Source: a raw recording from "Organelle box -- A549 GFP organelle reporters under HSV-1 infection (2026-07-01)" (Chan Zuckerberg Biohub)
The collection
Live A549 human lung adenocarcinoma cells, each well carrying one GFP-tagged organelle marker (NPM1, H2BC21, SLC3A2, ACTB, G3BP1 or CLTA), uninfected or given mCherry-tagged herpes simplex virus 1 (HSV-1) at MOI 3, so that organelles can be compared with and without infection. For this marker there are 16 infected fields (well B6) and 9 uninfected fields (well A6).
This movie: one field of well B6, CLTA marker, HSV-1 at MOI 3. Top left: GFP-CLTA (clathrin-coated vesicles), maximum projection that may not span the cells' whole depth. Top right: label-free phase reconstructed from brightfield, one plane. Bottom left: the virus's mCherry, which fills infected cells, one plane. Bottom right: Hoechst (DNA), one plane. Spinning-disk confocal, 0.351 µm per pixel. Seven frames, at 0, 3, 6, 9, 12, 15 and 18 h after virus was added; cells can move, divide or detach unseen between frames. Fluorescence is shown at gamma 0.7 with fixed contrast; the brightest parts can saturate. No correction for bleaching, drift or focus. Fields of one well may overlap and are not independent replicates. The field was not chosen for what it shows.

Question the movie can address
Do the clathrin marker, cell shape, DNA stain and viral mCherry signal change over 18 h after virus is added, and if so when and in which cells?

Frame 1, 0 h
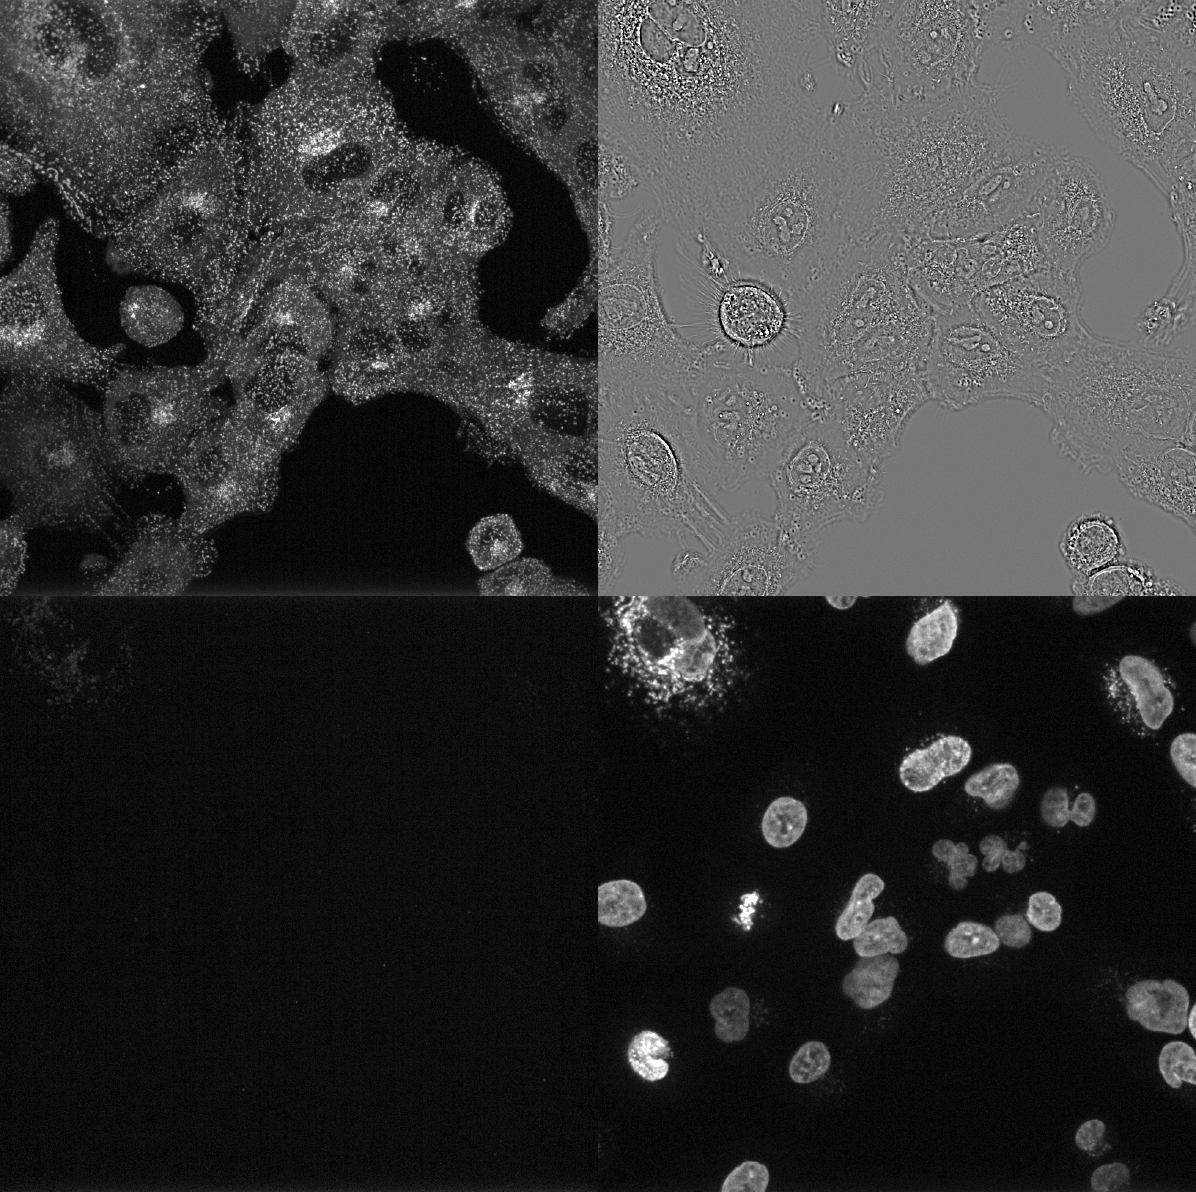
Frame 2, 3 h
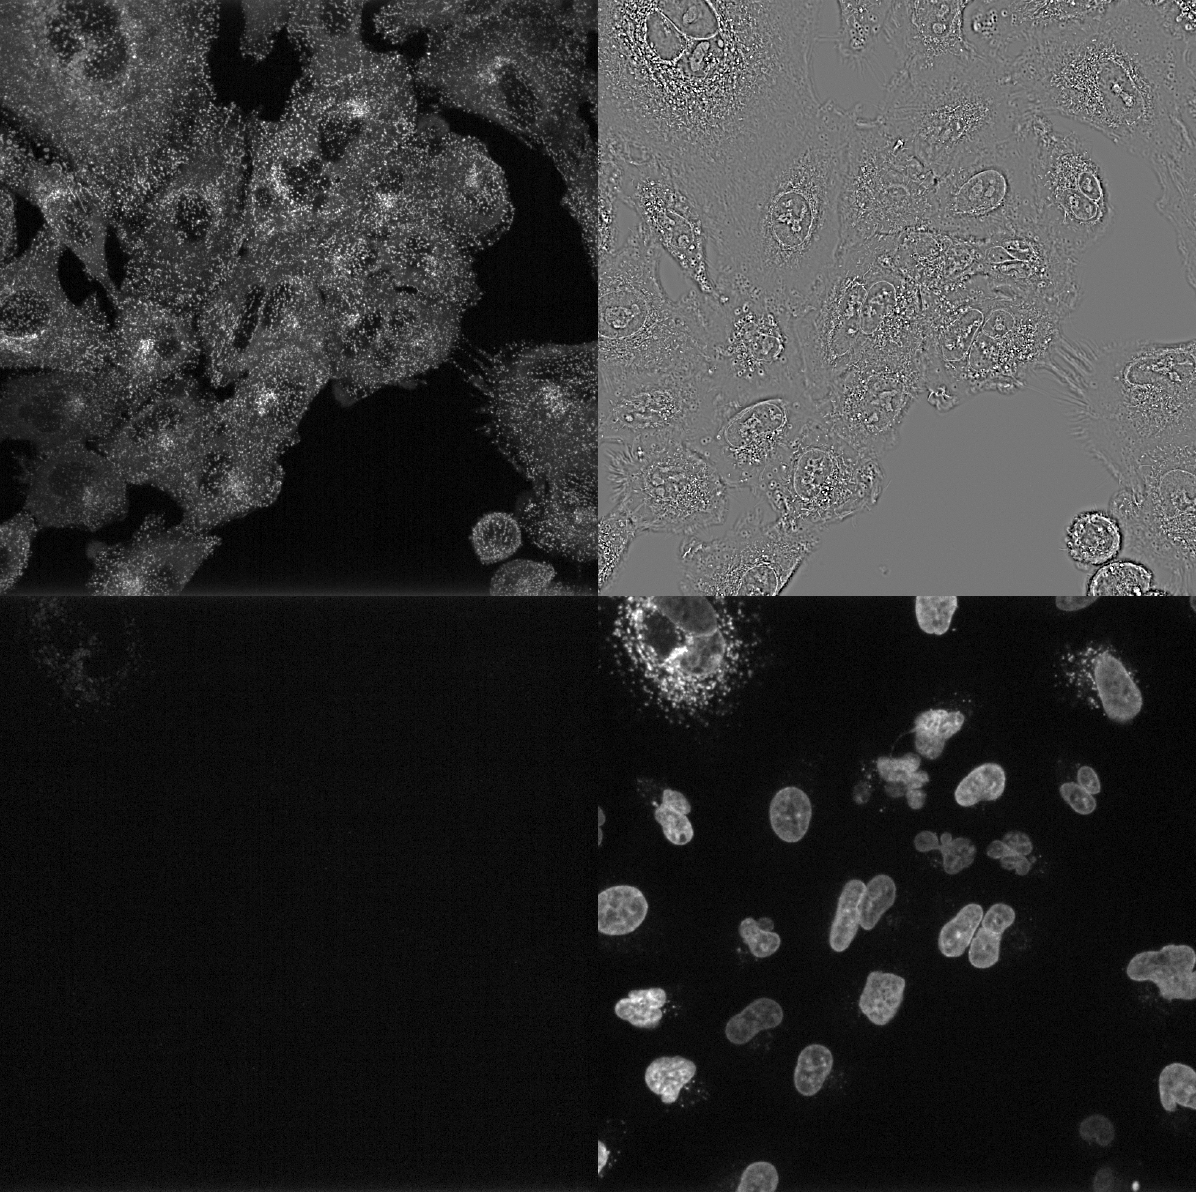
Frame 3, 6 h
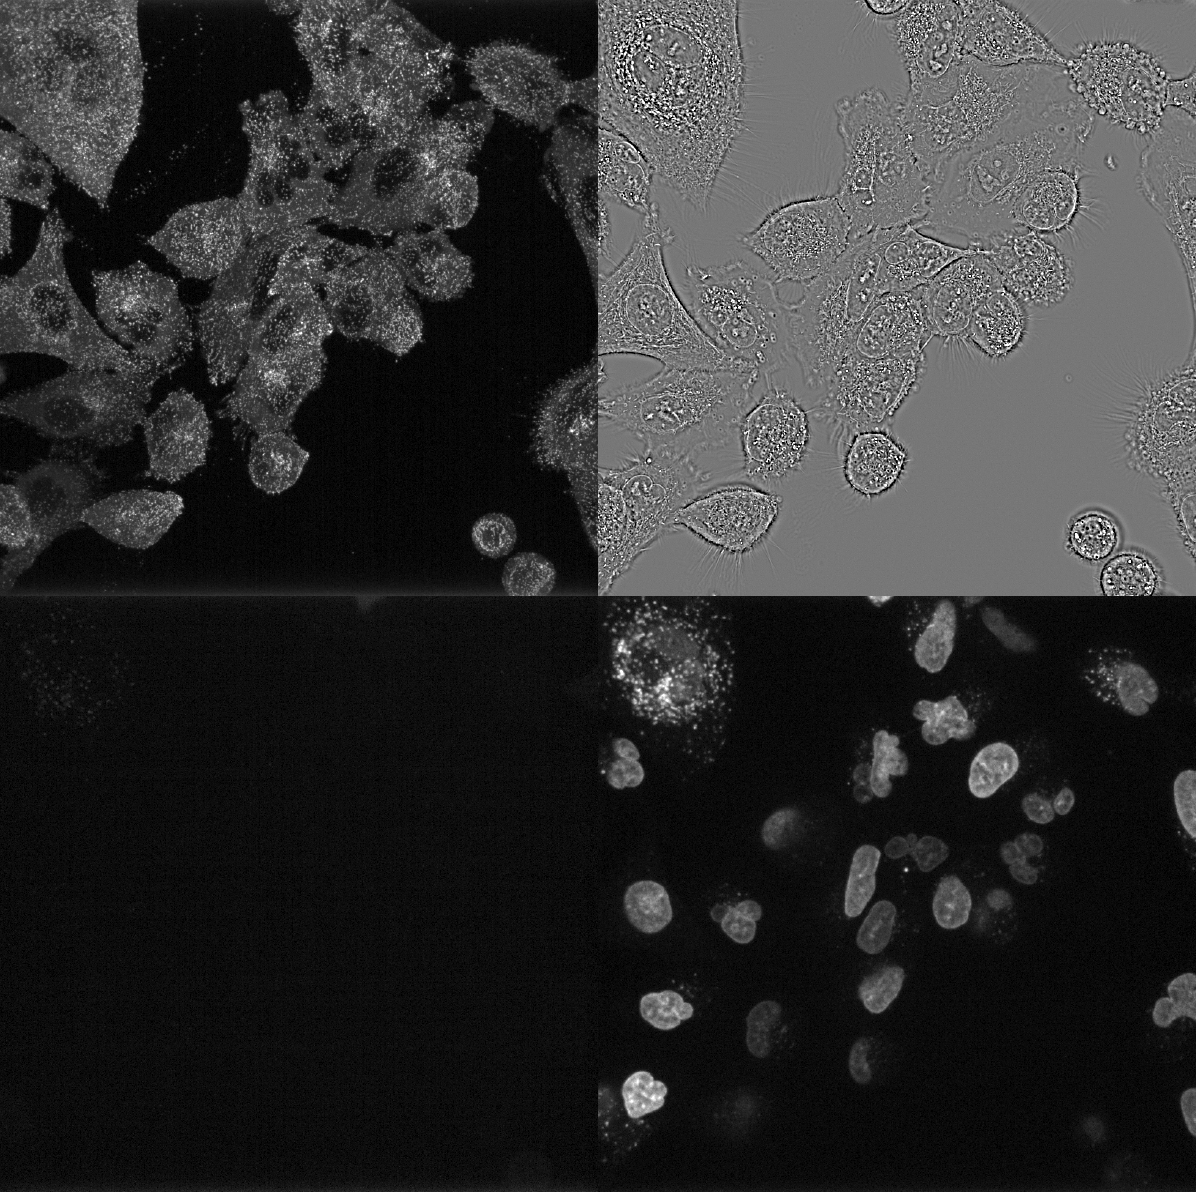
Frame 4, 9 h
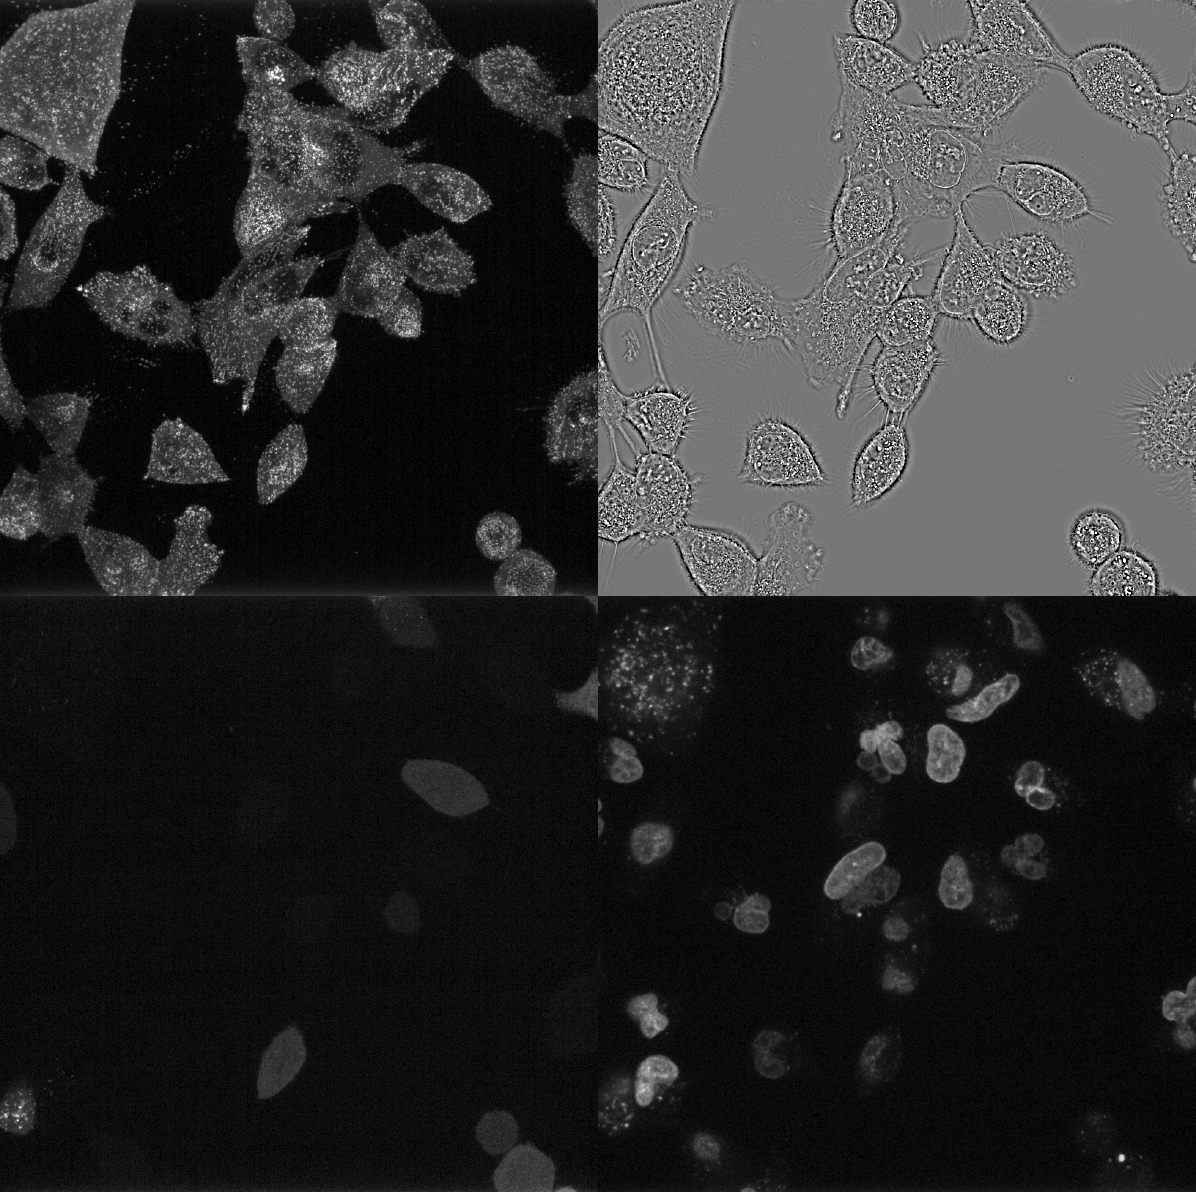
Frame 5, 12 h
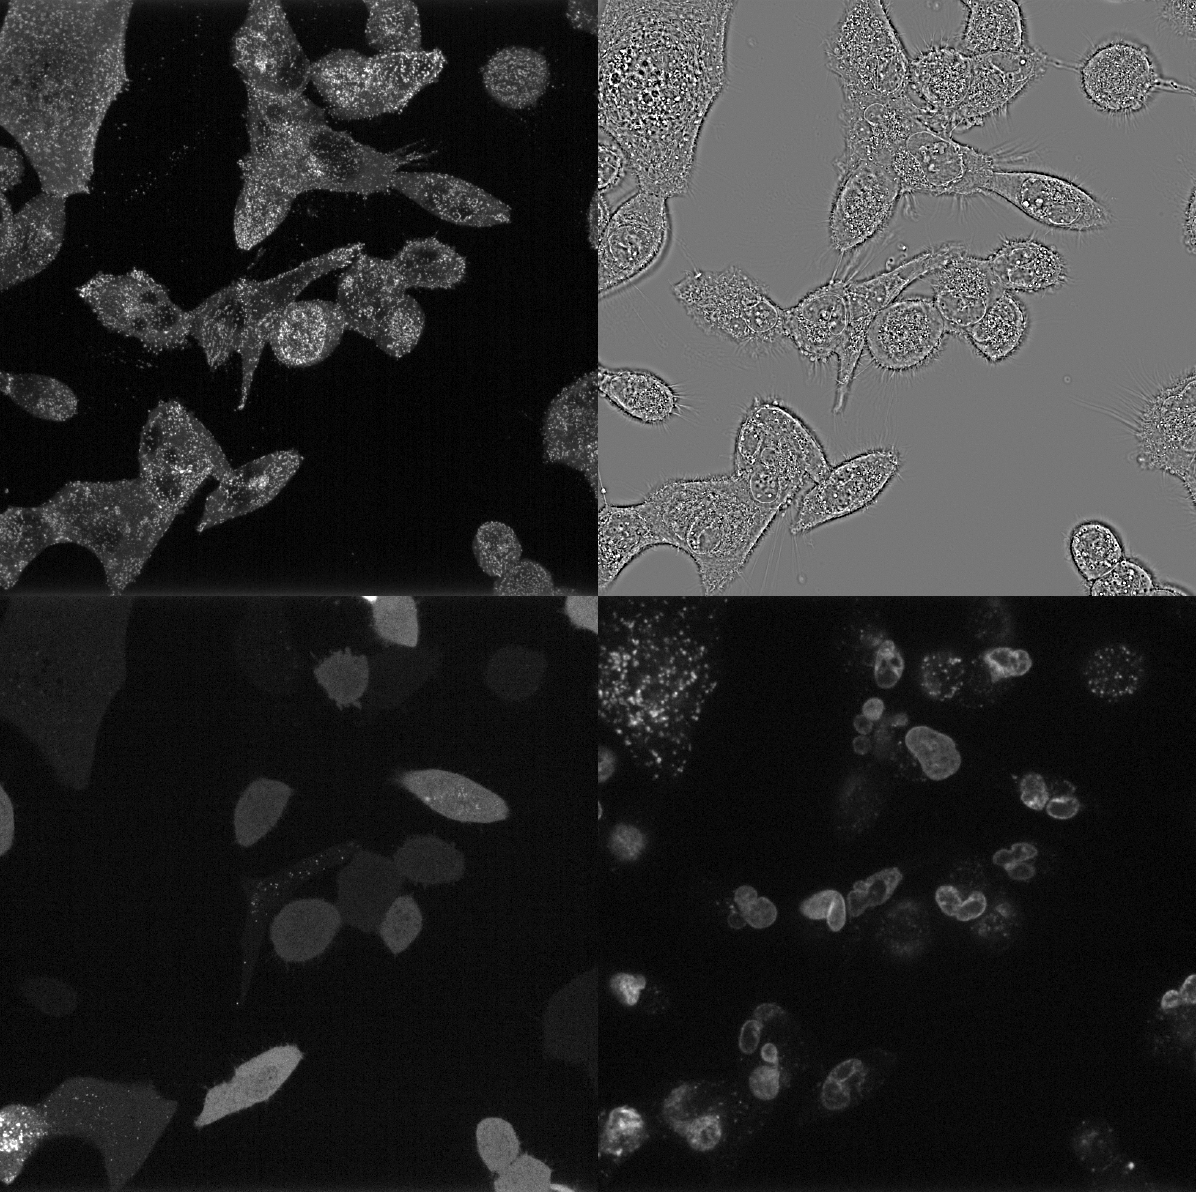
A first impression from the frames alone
Cells retract nearly together between 3 and 6 h, before most show viral mCherry, while expression then spreads asynchronously over about 12 h. Frames: the sheet is flat at 3 h. By 6 h many cells are shrunken or rounded with retraction fibres, and mCherry is faint in only about three cells. Reporter onset is then staggered from 6 to 18 h. Per the notes, cover falls from 71% to 50% to 35%, other infected fields match and uninfected fields keep spreading. Inference: a near-synchronous shape change followed by asynchronous expression suggests a trigger common to all cells. Candidates are entry or tegument proteins, immediate-early proteins, a secreted signal or the inoculum itself. Late reporter detection alone would be expected to make retraction times vary as well, unless 3 h sampling hides that.

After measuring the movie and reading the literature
Infected cells shrink hours before virus marker appears
In the four filmed areas examined from one infected dish well, lung cancer cells began pulling in between 3 and 6 hours after herpes simplex virus was added, mostly before the virus's red marker could be seen; not all cells did so together, and what sets it off was not tested.

What triggers the retraction could not be tested: there is no mock inoculum or inactivated virus, and frames are 3 h apart. The one test available, whether cells that retract later also express later, held clearly in one of three fields.

HSV-1 is known to make cells round up and lose contact with neighbours (PMC10317221). Here that begins before mCherry is visible in most cells. Cover fell between 3 and 6 h in 4 of 4 infected fields from one well, with at most 2% of cell area mCherry-positive at 6 h; 2 of 2 uninfected fields from another well kept spreading. Retraction fibres and rounded cells are plain at 6 h. Of 57 tracked cells without mCherry at 6 h, 51 already had rough phase texture, though some cells so scored still look spread.

The first reader's synchrony is not confirmed. By 6 h, 43-58% of the final cover loss had occurred; interpolated 10-90% spans ran from about 3.5 to 9-11 h. Flat cells sat beside rounded ones at 6 and 9 h. Against this, retraction was tighter than the reporter in hours (IQR 3.3-4.0 versus 4.7-5.7 h), although not relative to its median, and field totals cannot separate staggered onset from slow contraction.

All 6 cells scored flat at 6 h were mCherry-negative at 12 h, compared with 11 of 54 rough cells (p=0.0002). But 5 of the 6 come from B6_13, and a looser cutoff weakens the contrast (9 of 17 against 8 of 43). Within fields, roughness at 6 h versus mCherry at 12 h gave rho 0.82 in B6_13, 0.17 in the main field and 0.04 in B6_6. The roughness score saturates, seeds were placed by hand, and single-plane mCherry may under-read thin cells.

I favour, as inference, an ordinary cytopathic effect that follows each cell's progress, with a reporter that becomes visible late (about 55%). A common trigger (20%) or a mixture (20%) remains open. Staggered reporter onset at similar MOI (PMC5671993), rounder fixed HeLa cells with more viral expression (PMC10374626) and viral tuning of adhesion (PMC5215335) make this unsurprising. The projection did not create the retraction, since single-plane phase shows it. What remains new is narrow: the timing of retraction against mCherry in live A549 cells in four fields of one well. The record has no paper.

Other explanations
(1) A trigger common to all cells, such as incoming virion components, inoculum or a secreted factor (about 20%). For: retraction precedes visible mCherry, its absolute spread is smaller than the reporter's, 11 of 17 cells still negative at 12 h were scored rough at 6 h, and two of three fields show no link between roughness and expression. Against: flat cells beside rounded ones at 6-9 h, cover still rising from 0 to 3 h in 4 of 4 infected fields, and the 6 of 6 flat/late cells. Not excluded. (2) Mixed: an early common component plus per-cell progression (about 20%); not separable at 3 h sampling. (3) Well-specific handling, focus or phototoxicity (about 5%). Against: GFP and phase agree and 2 of 2 uninfected fields spread under the same layout and spacing. One well per condition means a well effect is not excluded.

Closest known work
Nearest: PMC10317221 (opened, passages): rounding and loss of cell contacts are the classical HSV-1 cytopathic effect; a VP22-deleted virus makes all fibroblasts GFP-positive without rounding. Same: rounding and reporter signal can be uncoupled. Differs: opposite direction, fibroblasts. Left as new: only the timing of retraction against mCherry in live A549, in four fields of one well.
PMC5671993 (opened, passages): Vero, mCherry HSV-1, MOI 5, reporter onset varies by more than 3 h, mostly 100-300 min. Same: staggered reporter. Differs: much earlier onset; passages read do not time retraction.
PMC5215335 (opened, passages): pUL7-pUL51 stabilises focal adhesions; mutants lacking it make cells round faster. Same: viral control of rounding. Differs: no timing against a live reporter in the passages read.
PMC10374626 (opened, passages): HeLa at 12 h, a smaller, rounder infected subpopulation had higher viral expression and was later in infection. Same: shape tracks progress. Differs: fixed cells.
PMC6570482 (opened, passages): fibroblasts vary in timing and rate of ICP4 expression; passages read do not time shape.
PMC5676043 (opened, passages): single-cell CFP reporter variability, shape used as a predictor.
PMC5850386 (opened, passages): review of alphaherpesvirus actin effects, including pUS3-mediated stress-fibre loss.

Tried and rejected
Tile-level phase roughness versus mCherry: rough tiles at 6 h 54%, 39%, 71%, 54% in infected fields versus 8% and 14% in controls, but tile correlation with mCherry was weak (0 to 0.33 at 6-9 h), and rho reaches 0.45 in uninfected fields, so it cannot link retraction to expression. Hoechst at 6 h versus 12 h mCherry: rho -0.64 in B6_13, -0.40 (p=0.16) in main, -0.17 (p=0.49) in B6_6; confounded by one focal plane. Ambiguous tracks were omitted; two cells already round at 0 h in the main field were excluded.
Imaging: the GFP projection may miss depth and could hide thin edges, but single-plane phase shows the same retraction and a threshold sweep does not change it. mCherry is one plane, so thin flat cells could read dimmer and imitate the flat/late link; this is not excluded, though most late cells were scored rough by 9-12 h. Gamma affects intensities, not cover shape. 
Searches gave no direct match; they match titles and abstracts of open papers only.

